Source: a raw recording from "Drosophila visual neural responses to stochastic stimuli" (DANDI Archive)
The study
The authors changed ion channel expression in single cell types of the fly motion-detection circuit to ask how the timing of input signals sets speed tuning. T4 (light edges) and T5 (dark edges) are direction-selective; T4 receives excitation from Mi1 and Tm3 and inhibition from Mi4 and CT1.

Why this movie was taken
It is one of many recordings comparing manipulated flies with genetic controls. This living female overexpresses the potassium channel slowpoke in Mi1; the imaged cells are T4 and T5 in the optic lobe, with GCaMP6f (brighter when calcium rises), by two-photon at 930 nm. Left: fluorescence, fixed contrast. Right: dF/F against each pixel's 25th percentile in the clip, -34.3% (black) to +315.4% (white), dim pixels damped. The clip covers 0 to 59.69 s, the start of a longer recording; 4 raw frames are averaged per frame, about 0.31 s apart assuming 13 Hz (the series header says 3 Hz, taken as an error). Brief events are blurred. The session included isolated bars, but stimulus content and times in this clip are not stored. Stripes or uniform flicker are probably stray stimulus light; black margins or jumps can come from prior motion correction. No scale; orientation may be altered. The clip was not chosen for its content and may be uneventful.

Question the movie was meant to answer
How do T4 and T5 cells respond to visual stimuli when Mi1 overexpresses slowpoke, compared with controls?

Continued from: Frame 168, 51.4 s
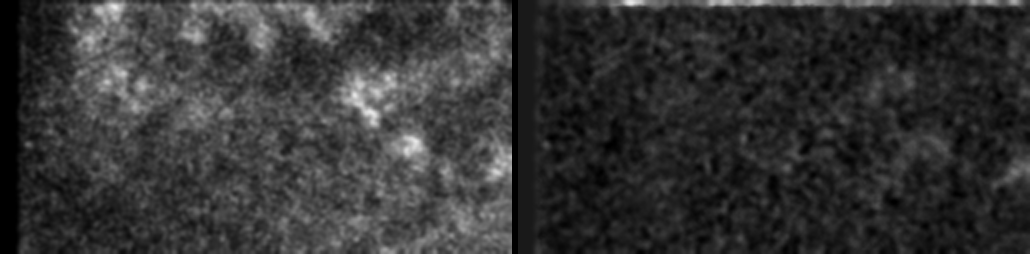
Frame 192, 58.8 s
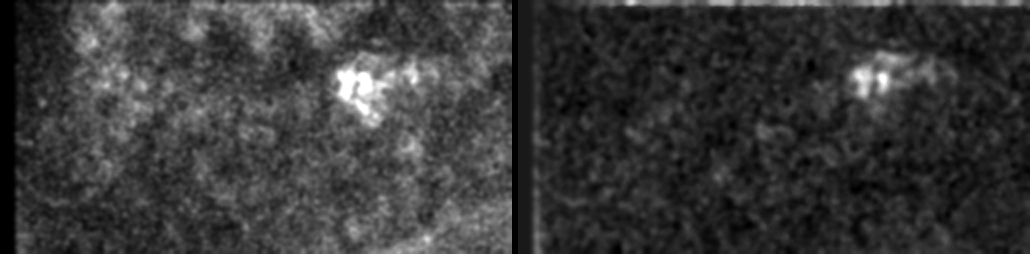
The branched arbor now gives its own strong calcium response, its clearest in the clip. It starts to rise at about 57.5 s and climbs over the next 1.3 s, so that by 58.8 s two adjacent swellings are strongly raised, with a weaker signal running along its upper branch, and raw fluorescence rises too. A small patch just beyond the arbor, away from the fibre bundle, rises with it from 58.2 s. The scalloped tissue keeps its outline and the arbor's small neighbouring patch dims, so calcium entry into one or a few T4/T5 neurites fits better than a general return to focus. The swellings may be varicosities. Most other flies of this dataset, controls included, also become active at about this time, so a shared stimulus probably drives it. The fibre bundle had sharpened by 57.5 s, so a focal shift may add to the rise; decay in place would favour calcium.

Before this most neurites are quiet. A spot at the margin beyond the small patch rises at 55.1 s, is most compact at 56.3 s and is gone by 57.8 s, perhaps a single terminal's transient, though that tissue was already visible and drifts. Slowpoke's effect remains unreadable.

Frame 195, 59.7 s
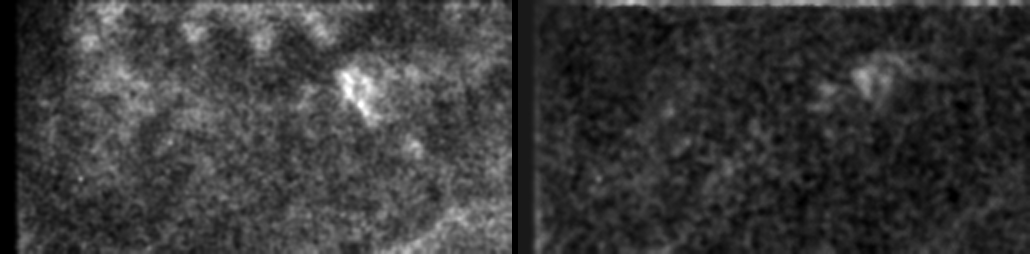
The branched arbor's calcium response decays in place, meeting the test set at 58.8 s and making calcium entry into one or a few T4/T5 neurites the best explanation. Its two swellings stay strongly raised at 59.1 s and weaken by 59.4 s. At 59.7 s the swelling farther from the fibre bundle still keeps about two thirds of its peak rise and the nearer one about half, so the response has not ended when the clip does. The signal in the upper branch fades with them, and the scalloped tissue keeps its outline. The swelling nearer the fibre bundle dims first, perhaps because its input ended sooner or its calcium cleared faster. A small focal change may contribute, since the arbor's neighbouring patch sharpens at 59.4 s.

The weak dF/F patch just beyond the arbor, away from the bundle, raised since 58.2 s, holds steady while the swellings decline. It may belong to a neighbouring cell, and shows no clear advance. Responses are clear in this fly, yet without cell type or exact stimulus timing they cannot show what slowpoke in Mi1 does to T4.

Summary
T4 and T5 compare light signals from neighbouring points in visual space and send direction-selective output to four lobula plate layers (PMC7069908). In T4, Mi1 supplies part of the excitation, so extra slowpoke could change when it arrives. Here GCaMP6f showed mostly quiet neurites crossed by four travelling calcium responses, two in each direction. A weak sweep at 11.7 to 13.2 s and a stronger one at 23.1 to 26.2 s moved toward the fibre bundle; a very strong one at 33.5 to 35.4 s and a weaker one at 46.2 to 48.3 s moved away from it. Each advanced by a fifth of the field in about 0.5 to 0.6 s, with earlier members fading behind. Other responses stayed in place: 20.0 to 20.9 s, about 41.5 to 45.2 s, and the branched arbor from 57.5 s, still partly raised at 59.7 s. The sweeps probably reflect bars or edges crossing the retinotopic map. Movement through focus explains much of the slow change before about 11 s and may alter fine detail later.

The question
The movie answers this only in small part. T4 and/or T5 neurites in this fly respond strongly and in order to what is very probably a moving stimulus. Five other recordings of the dataset, three of them controls, are also active at similar times, and those in which the sweeps could be followed clearly show the same directions. In three of them, one more Mi1-slowpoke fly and two controls, the pace was broadly similar. So visual drive survives the manipulation. That pace is set by the stimulus, and does not measure the timing inside T4. The effect of slowpoke in Mi1 cannot be read: the stimulus log is missing, and T4 cannot be separated from T5, which could account for any response since its main input does not come from Mi1. Averaging to about 0.3 s also hides the kinetics that would show altered timing.

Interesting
1. Sweeps in opposite directions used partly separate bands of tissue, and the separation is clearer in some of the other flies. This suggests direction-selective terminals in different lobula plate layers. Confidence is moderate. Bars in known directions, with layers marked, would test it.

2. Two sweeps per direction could be light and dark edges, one for T4 and one for T5; another laboratory's T4/T5 recordings begin with bright and dark edges moving in four directions to identify terminals (PMC13211874). Confidence is low. The stimulus log would settle it, and would let T5 serve as the within-fly comparison for slowpoke.

3. During sweeps each site was bright for about a second or less, but the 41.5 to 45.2 s cluster and margin neurites at 26 to 32 s stayed raised for several seconds. Stimuli that linger on, or move along, one part of the map may explain this; drift may add to it. Confidence is low to moderate. Receptive-field mapping and a calcium-insensitive second fluorophore would test it.

